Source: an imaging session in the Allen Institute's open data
# A slow wave, a shared burst and no learning: 24 motor cortex cells in a brain-computer interface session

A mouse can learn within minutes to raise the activity of one cortical neuron, if that neuron brings it water. In this session the chosen neuron did not become more active, and the recording shows what the surrounding circuit was doing instead.

The tissue's glow rose and fell about once every 1.6 seconds, at rest and in the task, and calmed while the mouse drank. Some cells fired in step with this wave, and the wave helped to nudge the water spout forward while the chosen neuron was quiet. When that neuron did fire, it tended to do so with a group of partners. Those partners also had an unexplained habit of becoming active seven seconds into a trial. Three other cells were almost silent for 24 minutes, apart from three long episodes that they shared.

All of this comes from one mouse on one day. Results from other work are marked as such, and so are guesses.

## The circuit and the task

The cells lie 125 micrometres deep in primary motor cortex, near the top of layer 2/3. Excitatory neurons in this layer connect with one another, receive input from sensory cortex and thalamus, and drive the deeper neurons that carry commands out of the cortex. In this six-month-old female mouse, excitatory neurons made the calcium indicator GCaMP6s. A short bout of spikes appears as a transient, a brief rise in fluorescence.

The experimenter picked 24 cells, which were imaged about 19 times a second. Their activity was sparse. The median cell produced 2.7 clear transients a minute, with a range across cells of 0.5 to 9, and was active 6% of the time. A typical transient lasted 1.0 second at half its height. Sizes below are given in standard deviations (SD) of each cell's own signal.

One cell, the conditioned neuron, controlled a motorised spout. Each trial began with a tone. Whenever fluorescence at that cell passed a threshold, the spout stepped towards the head-fixed mouse. Nine steps, about 6 millimetres, brought it within reach. If it arrived within 10 seconds, a lick released water. There were 100 such trials.

Unusually, every trial ended with about 2.4 seconds of blue light, which on successful trials began a little over 2 seconds after the reward. The mouse had received brain injections, so the light was presumably meant to manipulate neurons, but the records do not say which neurons or in which direction. The detector was blind while the light was on. Nine further complete trials used only a masking flash.

## 1. The whole field pulses at 0.6 hertz

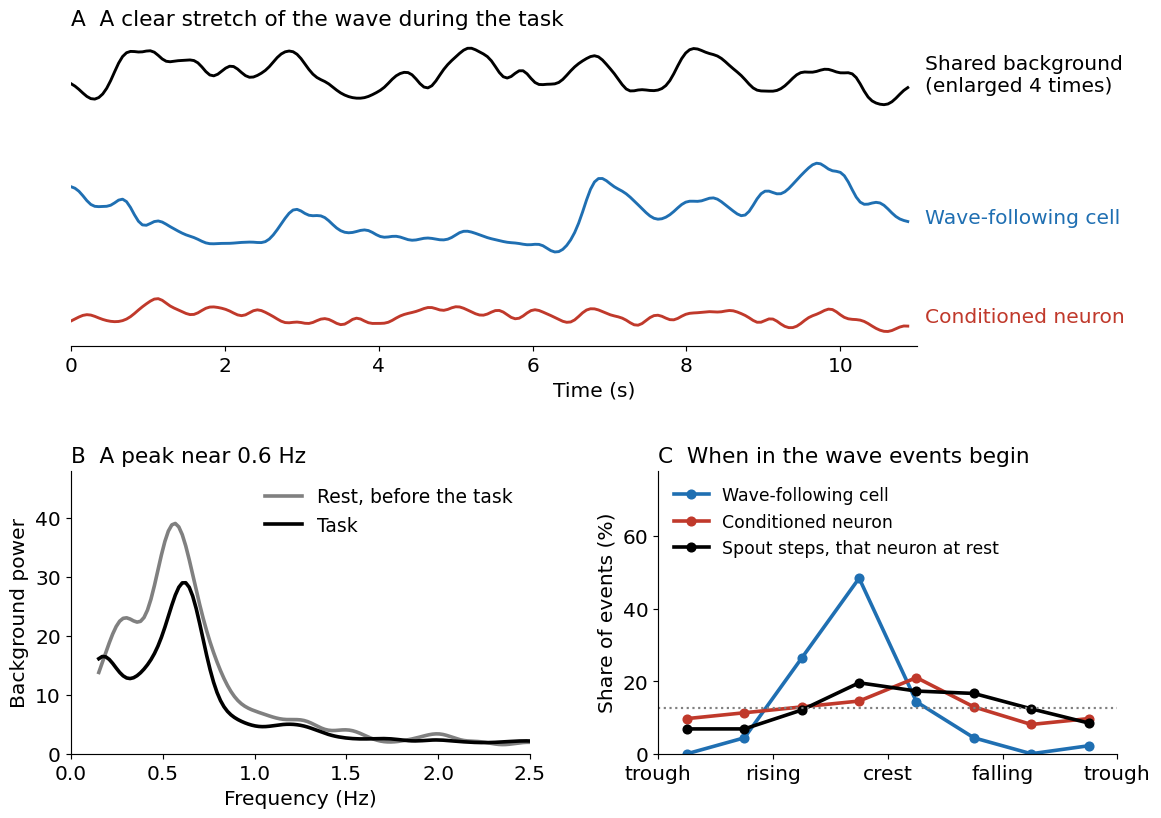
All 24 cells sat in a shared background glow that rose and fell rhythmically (panels A and B). Its frequency was 0.57 hertz at rest before the task and 0.63 hertz during it. Power at the peak was five to six times that at 1 hertz. The wave reached every cell within 0.14 seconds of the common timing. It was small: at the conditioned neuron it measured about one seventh of a typical transient.

Several features suggest that the wave is neural. It rose faster than it fell, as calcium signals do. Its frequency wandered, with the middle half of eight-second stretches peaking between 0.46 and 0.64 hertz. It did not follow the measured displacement of the brain (correlations of 0.05 or less in size), although that was sampled only once a second. And it was there at rest, before the blue light was first used.

The likely source is the neuropil, the mesh of axons and dendrites around the cell bodies. Other work, in anaesthetised mice, shows that neuropil calcium closely follows the local electrical field, including slow oscillations (Scientific Reports, 2023, PMC9950142). The wave is therefore probably synchronous input that waxes and wanes across the patch.

Drinking interrupted the wave. Just after reward it was about 40% smaller than at the end of failed trials, and it had recovered by the next tone. Over longer stretches it was steady, as strong in the most active third of the task as in the quietest, and no stronger late than early. This looks more like a rhythm of quiet waking than like deepening drowsiness. Some indicator-expressing mouse lines also produce abnormal, epilepsy-like events (eNeuro, 2017, PMC5604087). Those events are very large, unlike this modest ripple, but without an electrical recording an abnormal origin cannot be excluded.

## 2. Some cells ride the wave, and one of them stops for reward

Cells differed in how closely they followed the wave (panel C above). Three began at least 90% of their transients in the half of the cycle spanning the rise and the crest, where chance would give 50%. The median cell began about 70% there, perhaps partly because any shared burst also lifts the background. The conditioned neuron began only 60% there.

The most faithful follower began 93% of 91 transients in that half. Its largest transients were just as tightly timed, so they were not merely background leaking into the cell's signal. This cell also behaved opposite to most others. It was the only one whose activity fell reliably both before and just after reward. It started one transient in the two seconds after all 38 rewards combined, where its usual rate predicts about seven. Over the session it became busier, active for 5.5% of the first 25 trials and 21.5% of the last 25.

Excitatory cells in one patch thus seem to listen to different inputs. A plausible reading is that the slow input carries this cell to threshold while the mouse is idle. Around reward the cell may simply lose that drive as the wave weakens, or it may be shut off by inhibition. Its growing activity might reflect a mouse that was gradually losing interest. That is a guess: arousal was not measured, and late in the session the mouse still typically licked about 0.1 second after the spout arrived.

## 3. The spout often moved without the neuron, and the neuron did not learn

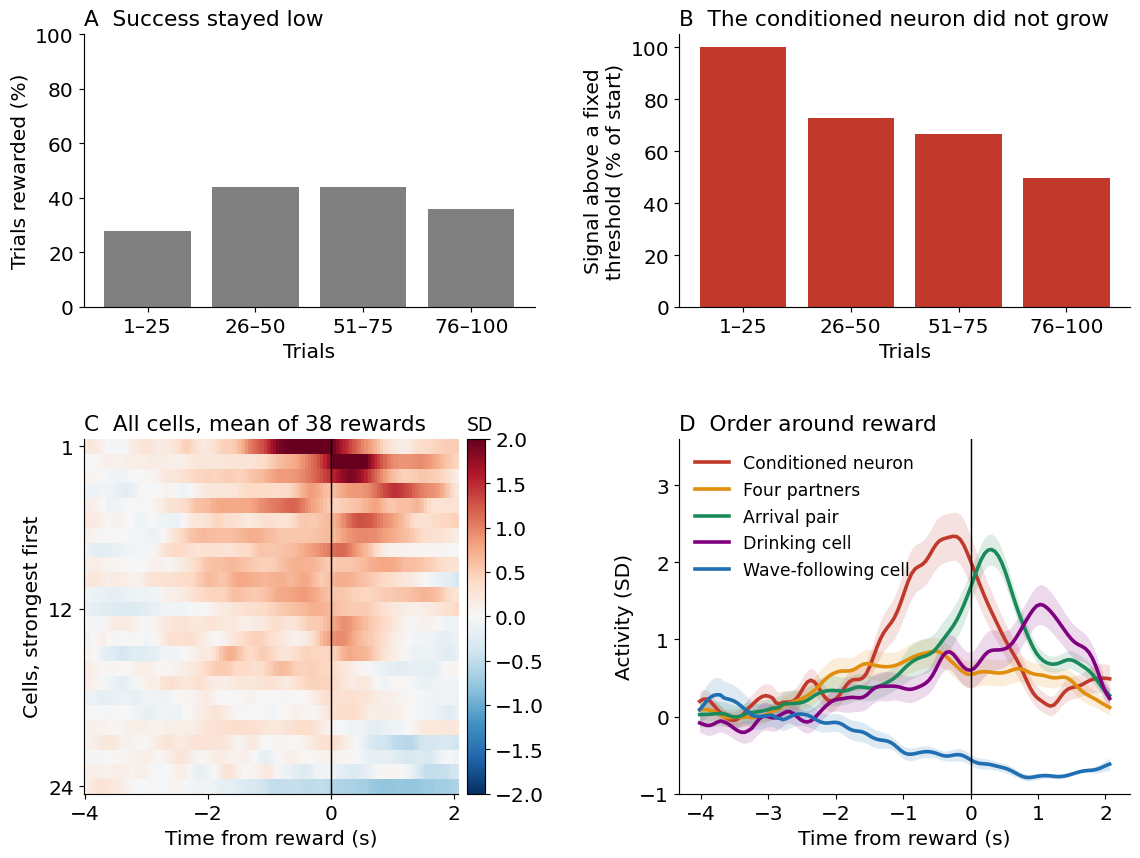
The mouse earned water on 38 of 100 trials. Successive blocks of 25 trials gave 7, 11, 11 and 9 rewards (panel A). The early improvement is within chance, and it coincided with the experimenter making the task easier at about trials 14 and 26. On successful trials the spout took a median of 5.5 seconds to arrive and did not get faster.

The conditioned neuron's signal above a fixed threshold fell by half from the first block to the last (panel B). Much of that fall seems to be a dimming of its resting fluorescence, which could be optical drift. Its transients showed no growth either, numbering 23, 13, 20 and 12 in the four blocks. Their overall rate, 3.7 a minute, lay between the rates in two rest recordings before the task, 3.5 and 7.0. The tone did not lift the cell above its usual level. For comparison, a study of this task in ten mice found that the conditioned neuron's response roughly doubled by trial 40 (bioRxiv preprint, 2026, PMC12991118).

The neuron did decide most outcomes. It was clearly active in the last two seconds of 32 of the 38 successes, but at any time in only 12 of the 62 failures. The deciding transient typically began 1.1 seconds before the reward.

Yet the spout also crept forward unprompted. Of 651 steps, 66% came while the neuron was below the level of a clear transient, and 49% while it was at or near rest. Even on failed trials the spout typically made five of its nine steps. Measurement noise probably supplied much of this drive, since the threshold crossings at rest were flickers without the slow decay of a calcium signal. The wave, whose glow leaks into the cell's signal, helped them over the threshold. Of the steps made with the neuron at rest, 65% fell in the upper half of the wave, against 44 to 54% by chance.

Learning requires the brain to discover which of its own events moves the spout. Here about half of the feedback had little to do with the target cell. That may have hindered learning, but one session cannot show that it did.

## 4. The conditioned neuron fires in company

Reward came in the middle of a broad event (panels C and D above). With the shared background removed, 9 of the other 23 cells were reliably active in the two seconds before reward, and 14 in the second after it. On held-out stretches of the recording, the other cells predicted 23% of the variance in the conditioned neuron's activity.

On average the event had a coarse order. Four partner cells climbed to a plateau about two seconds before reward, although this head start was clear in only 14 of the 38 trials, and over the whole task they rose with the conditioned neuron without a lag. The conditioned neuron rose steeply about 1.2 seconds before reward and peaked at 0.3 seconds before. A pair of cells then rose as the spout arrived and peaked 0.3 seconds after the rewarded lick. One cell peaked at 1.0 second, near the end of a licking bout that typically lasted 1.2 seconds. These last three cells kept their timing to about 0.1 second in alternate trials. The finer order among all the responding cells was not reproducible.

The conditioned neuron's peak before reward is guaranteed by the task, so its unrewarded transients are more informative. The four partners rose by about 0.6 SD with both unrewarded and rewarded transients, about 30 of each. They accompany the neuron whatever the result, and they already did so at rest before the task. The arrival pair rose by 0.6 SD in the first 1.2 seconds of rewarded transients but by only 0.06 SD in unrewarded ones, after which it rose later and less. The pair was also more active before rewarded transients began, and whenever the spout was within its last few steps. It seems to follow the nearness of the spout, or preparation to lick, more than the burst itself.

The shared event probably accompanies a body movement. The brain shifted about 1.1 micrometres between successive measurements when the group was active, against 0.5 when it was quiet. Displacement itself accounted for only 1 to 16% of any cell's variance. Allowing for it shrank many of the smaller reward responses but left the strongest standing. The mouse may have been winning water with an occasional fidget that happened to recruit the right cell.

## 5. The partners stir seven seconds into the trial

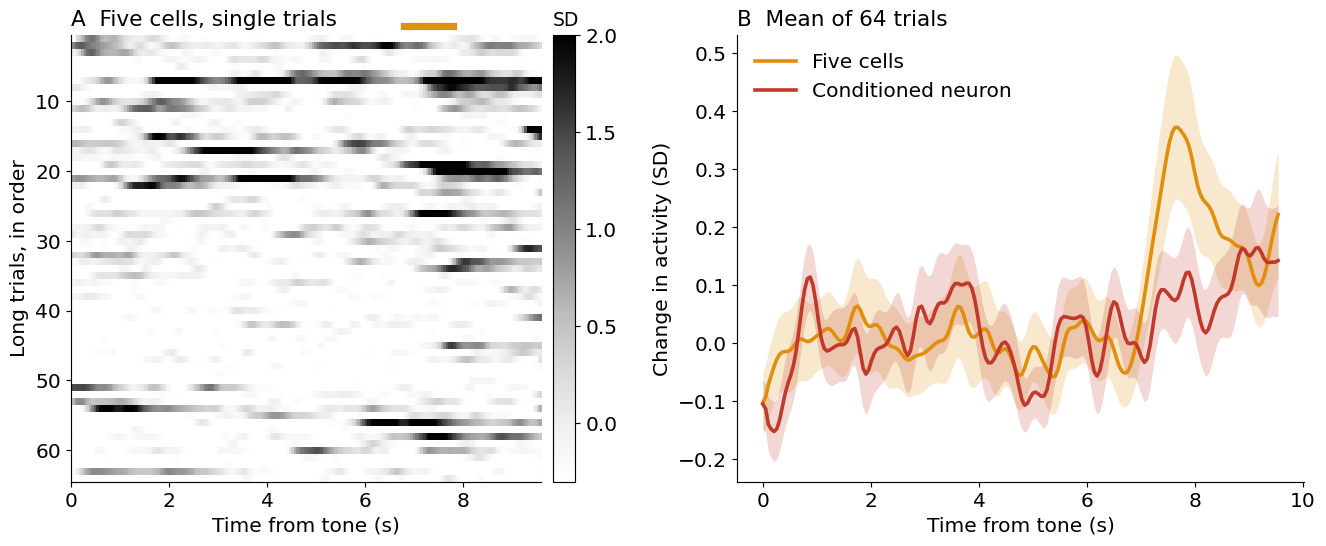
In 64 trials the spout had still not arrived after 9.5 seconds. In these trials five cells, the four partners and the cell that peaks during drinking, showed an abrupt rise about 7 seconds after the tone (orange bar in panel A). Their average peaked at 7.6 seconds, and odd and even trials each gave a peak at 7.7 seconds.

The rise occurred on a minority of trials. It exceeded half an SD on 18 of the 64, whereas a typical moment in the trial had 6 such rises. Randomly shifted trials produced so large a cluster, at any time, with a probability of 0.004. The five cells were singled out after the rise was noticed, but the average of all 23 unconditioned cells showed it too. Long trials tend to lack early bursts, yet the rise remained when every trial still running at each moment was counted. The conditioned neuron barely took part, although these trials are by definition ones in which it did little.

The behavioural log shows nothing scheduled at that moment, and the mouse licked near that time on only two trials. Brain motion roughly doubled over the following two seconds, which again suggests a movement. The rise was more than twice as large when the spout had just stepped, but its timing survived allowance for both steps and spout position.

One guess is that the mouse has a sense of the deadline and makes an effort when water is overdue. The rise was present by the eighth trial, so any such sense may date from earlier training. It tended to fade, from 0.67 SD in the first third of the session to 0.16 in the last, though that trend is uncertain, and it was not seen in the nine masking-flash trials that followed. An unlogged sound from the apparatus, to which the mouse habituated, would look much the same. The clock might also start from the previous blue light, which usually ended 2.2 to 2.5 seconds before the tone. The timing is well supported, and its cause is unknown.

## 6. A few cells carry the last outcome into the next trial

About seven seconds separated a reward from the next tone, with the blue light in between. One cell still reflected the outcome after that gap. In the first two seconds of the new trial it was active 30% of the time after a failure and only 4% after a success. A second cell leaned the same way, 23% against 7%. One of the arrival pair leaned the opposite way, 9% against 26%, though less reliably. Transients last about a second, so these differences are unlikely to be leftover fluorescence.

In the population as a whole the trace was weak. The 24 cells together ranked a held-out trial that followed success above one that followed failure 65% of the time, where chance is 50% (probability 0.04). They did about as well two to four seconds into the trial. The trace had no evident effect on performance: the mouse succeeded on 38% of trials after a success and 39% after a failure.

The study cited above describes activity that persists from reward until the next trial, and links it to the rewiring that accompanies learning. Here the clearest lasting effect of reward was silence. It need not be a memory held in cortex. A mouse that has just drunk may simply sit still for a while, and cells tied to movement would then stay quiet.

## 7. Three cells wait for something rare

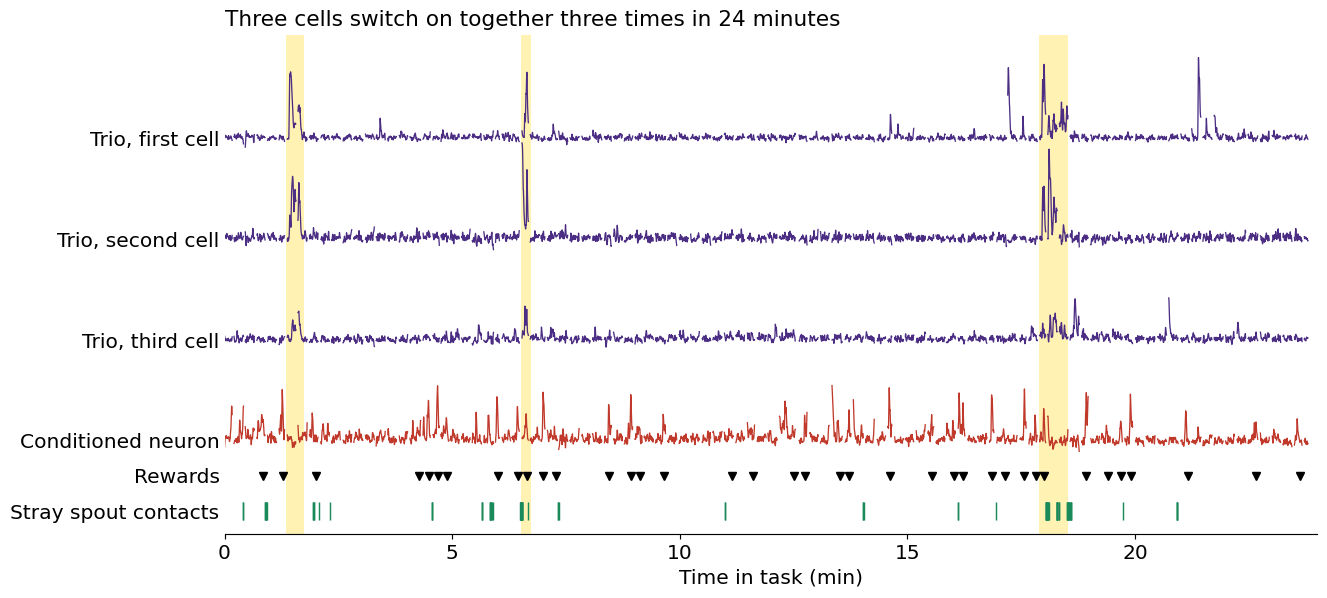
Three cells were nearly silent for most of the session. They switched on together three times, at 1.4, 6.6 and 18 minutes, for about 15, 5 and 30 seconds. These episodes made up 3.7% of the usable recording but held 62 to 89% of each cell's active time. At least two of the three were active together for about 25 seconds, where independent cells would overlap for about 2. They never joined up in nearly seven minutes of rest before the task.

The three had different time courses within an episode, so they were not one cell counted three times. Nor had they drifted into focus, because they were quiet at other moments when the brain was in the same position. A fourth cell joined the two long episodes, during which the other 20 stayed near or below their averages. The trio was quiet at 35 of the 38 rewards. Yet each episode began within ten seconds after a reward, a window that covered about a quarter of the recording.

Two of the episodes came with unusual contact with the spout. A quarter of all contacts away from the time of reward, 26 of 102, fell within three seconds of an episode, in 5% of the session (probability 0.03). The first episode had no contacts at all.

A rare, sustained action such as grooming after a drink would fit, with paws or tongue sometimes brushing the spout. No video was available to check this. Whatever the cause, these cells suggest that near silence in layer 2/3 can mean narrow selectivity. A ten-minute recording from the middle of this session would have missed the group entirely.

## What remains open

The blue light left no detectable after-effect. On the 62 failed trials, no cell's activity one to two seconds after the light differed reliably from its mid-trial level. That says nothing about what happened during the light. Because the light followed every one of the 100 trials, it could have blocked learning without leaving a visible mark. None of the nine masking-flash trials was rewarded, but they came last and are too few to serve as a control. The light, the noisy feedback and fading motivation all remain possible reasons why the neuron did not learn.

What the session does show is how much structure a small patch of motor cortex brings to the task. It had a slow shared rhythm, a group of cells that fired together around action, a cell that stopped when they started, and a trio reserved for rare occasions. The conditioned neuron was a loose member of the action group, and 38 rewards did not make it fire more.

